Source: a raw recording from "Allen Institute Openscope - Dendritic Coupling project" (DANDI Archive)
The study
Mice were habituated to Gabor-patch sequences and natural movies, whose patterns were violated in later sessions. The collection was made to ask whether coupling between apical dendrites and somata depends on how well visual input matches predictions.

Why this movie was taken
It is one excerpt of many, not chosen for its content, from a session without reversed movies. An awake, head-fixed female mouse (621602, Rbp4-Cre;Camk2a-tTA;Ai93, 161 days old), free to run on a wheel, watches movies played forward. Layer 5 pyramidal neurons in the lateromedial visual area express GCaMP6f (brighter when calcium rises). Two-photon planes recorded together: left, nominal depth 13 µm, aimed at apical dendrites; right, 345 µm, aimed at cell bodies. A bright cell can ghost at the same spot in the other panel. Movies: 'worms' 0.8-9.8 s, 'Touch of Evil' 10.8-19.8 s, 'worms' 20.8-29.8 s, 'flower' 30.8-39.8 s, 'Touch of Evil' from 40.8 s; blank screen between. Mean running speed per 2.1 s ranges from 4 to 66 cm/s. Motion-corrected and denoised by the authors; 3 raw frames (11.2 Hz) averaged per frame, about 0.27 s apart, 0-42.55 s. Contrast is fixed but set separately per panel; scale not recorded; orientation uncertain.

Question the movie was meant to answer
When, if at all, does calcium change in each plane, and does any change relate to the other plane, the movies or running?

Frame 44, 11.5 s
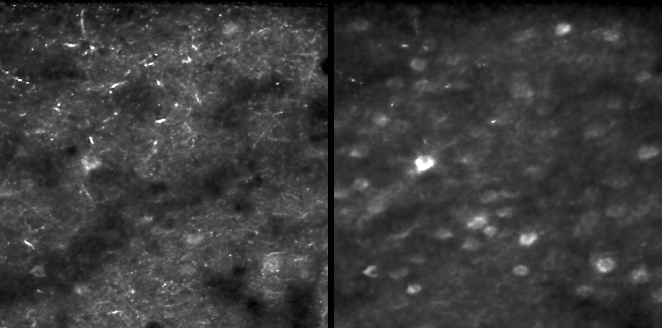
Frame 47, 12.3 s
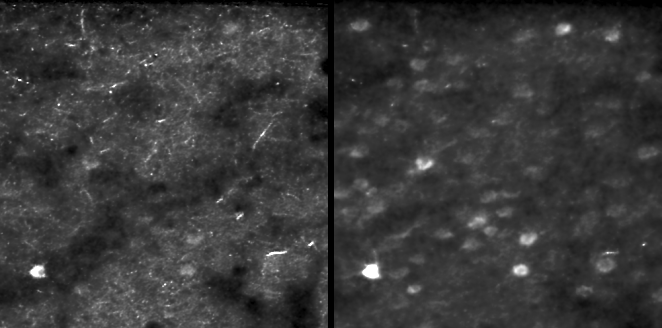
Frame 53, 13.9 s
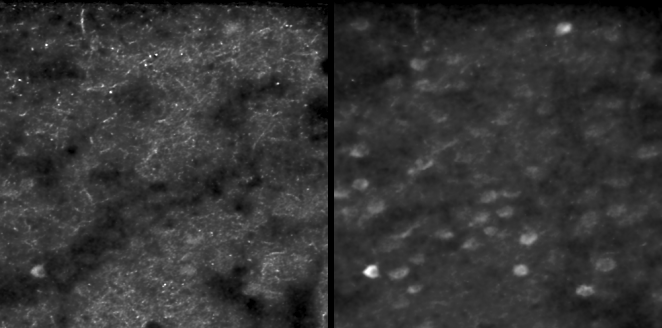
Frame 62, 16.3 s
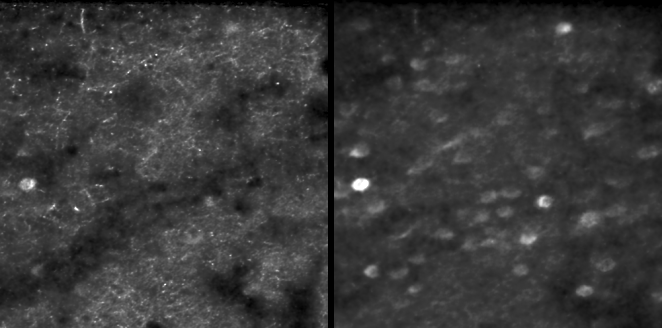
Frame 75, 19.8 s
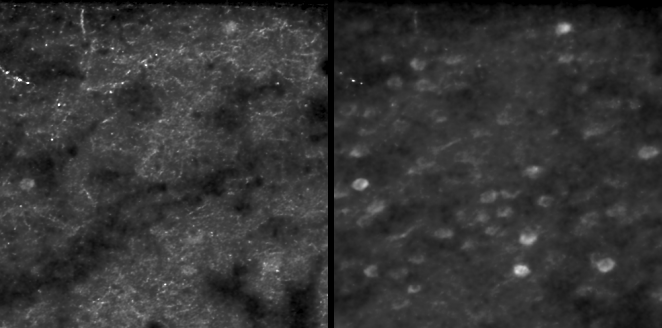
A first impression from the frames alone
One scattered tuft set returns at the same delay after both 'Touch of Evil' onsets. Seen: scattered segments light 0.4-0.7 s after onset at 11.5 and 41.5 s in nearly the same places (17 of 23 in my notes), while the 'flower' onset lights others. Known: layer 5 tufts receive feedback and back-propagating spikes. Inference: the drive is specific to the movie and reaches the tufts of a few neurons. A slow drift of spontaneous activity would be unlikely to restore one pattern after 30 s. Only two showings exist, and running was brisk at both.

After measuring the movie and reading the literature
Same dendrites flash at two movie starts
In a running mouse, much the same small set of layer 5 dendrites, with several deep cell bodies, lit up just under a second after one film clip began, at both of its two showings 30 s apart; three days later, with the mouse standing still, most of that set ignored both starts of the clip and fired during a different one.

The decisive test could not be run: scoring this pattern at every 'Touch of Evil' onset in the session, split by running and pupil. The one outside test of specificity, in the same mouse three days later, came out mostly against it.

Within the main movie the event is real. Scattered dendritic segments brighten together after 'Touch of Evil' begins, at 2 of 2 onsets, and at 0 of 3 onsets of other clips. The two evoked maps correlate at 0.72, highest of all distant frame pairs. Thirteen of 20 segments recur at a middle threshold, against fewer than one by shifted positions; the rest do not. Shared patches peak about 0.95 s after each onset, in 14 of 15 cases at frames 44-45 and 156-158. A template from the first showing rises 0.193 at the second and no more than 0.025 elsewhere.

Several neurons take part. Most patches follow a cell body in the central cluster, some resemble one near the top edge, and three follow another that also fires in 'worms'. Without crosstalk ghosts, five of seven responding somatic blobs respond at both onsets (7 of 41 each time, p = 0.0005). Parentage is inferred from timing. What drives the tufts, feedback or back-propagating spikes, is untested; frames of 0.27 s cannot order soma and tuft.

Time-locking is general. Full-length repeats of a clip match best at zero offset in 6 of 6 pairs in the somatic plane and 4 of 6 in the tuft plane, over three mice, and in 0 of 3 Gabor control pairs. Cut-off pairs under 2 s outside the main movie fail, 0 of 3.

On day 164, with the mouse still, ten of 15 patches are silent at 2 of 2 onsets, then fire together during 'worms' with the same two leading cell bodies. The three-segment group did respond at one of the two onsets, about 0.4 s late and weaker. So exclusivity to this clip is not supported, and neither drift nor running can be singled out. Large brightness jumps at frames 113 and 150 recruit nothing.

Could processing produce this? Motion, duplication and saturation do not. Three-frame averaging and denoising blur timing but would not copy a pattern across 30 s (inference). Excerpting matters more: about 1% of one session, with the event chosen after viewing.

The nearest paper opened is PMC6974354, with tuft-wide, soma-coupled, stimulus-selective events in V1 layer 5; PMC8397750 shows time-locked episodes to this film in V1. What is left is one mouse's example in LM tufts. No paper for the dandiset was found.

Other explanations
1. Chance recurrence of a spontaneous ensemble. For: only two onsets, chosen after viewing; most of the set fired on day 164 away from ToE onset. Against: top of all far pairs with equal delay, several somata together, general same-clip locking. About 10%.
2. Running or arousal transition. For: both onsets follow faster 2.1 s bins (56 to 43; 49 to 36 cm/s); panel brightness jumps at both; main group silent at 2 of 2 onsets when still. Against: the two largest brightness jumps, frames 150 and 113, recruit nothing (template 0.000 and 0.002); slowing at 19-21 s and 28-31 s does not either; three segments fired at one still onset. As sole cause about 5%; as a gain factor about 40%, untested.
3. Generic visual onset. Against: 0 of 3 other onsets. About 3%.
4. Crosstalk from somata. Soma ghosts at (163,90) and (220,147) are in the left map; 17 segments are thin and off the somata. Explains the ghosts only.
5. Motion, splicing or processing. Against: a check. Under 2%.
6. Tuft-only feedback. Against: 5 somata also rise at both onsets; 0.27 s frames cannot order them. About 15%.

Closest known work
Nearest: PMC6974354 (opened at passages). V1 layer 5 soma, trunk and tuft imaging: tuft-wide events, about 3% branch-specific, strongly coupled to somata; visual stimulation and running raise activity without altering coupling; tufts orientation-selective. Same: many segments with a matching soma, and stimulus selectivity. Differs: V1, sparse labelling, gratings.
PMC8397750 (opened at passages): V1 excitatory neurons give episodes precise in time to repeated Touch of Evil, with gain unstable over weeks. Same: time-locked episodes. Differs: V1, not tufts.
PMC8397766 (opened at passages; abstract): natural-movie responses drift across sessions. Same: possible reason for the later absence. Differs: V1, not tufts.
PMC10860604 (opened at passages): Rbp4 layer 5 apical dendrites and somata, not in the same neurons, Gabor sequences.
PMC10244179 and PMC11677229 (abstracts only): LM feedback to V1 dendrites; stimulus-selective tuft-wide spikes in barrel cortex.
Left as new: an example, from one mouse, of layer 5 tufts in LM locked to a natural movie.

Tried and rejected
Corrected from my first report: I wrote that the segments stay dark at both day 164 onsets. Two of 15, (109,57) and (140,91), in fact peak there at frame 9, 1.3 s after the first onset, at 7.1 and 8.5 SD; a third, (113,115), rises weakly (2.7 SD), and R(93,189) is highest at that frame but faint (0.019, SD 0.006).
Rejected: generic onset; duplicates, shift, saturation; single-neuron tuft; brightness jump as cause, though brightness and template rise correlate at 0.26 outside the onsets.
Unfavourable: ghost removal weakened the soma p from 0.00013 to 0.0005-0.002. Day 164 left-plane pairs rank only 3 of 27, so tuft silence may partly be weak signal, yet the same template reached 0.49 there at frame 101. Patch (60,186) joins that event but is brighter at frame 38. Day 167 forward starts at 0.8 and 40.8 s: aligned 0.012 left and 0.040 right, rank 2 and 3 of 5, no recurrence. Template on another mouse, as negative control: maximum 0.04.

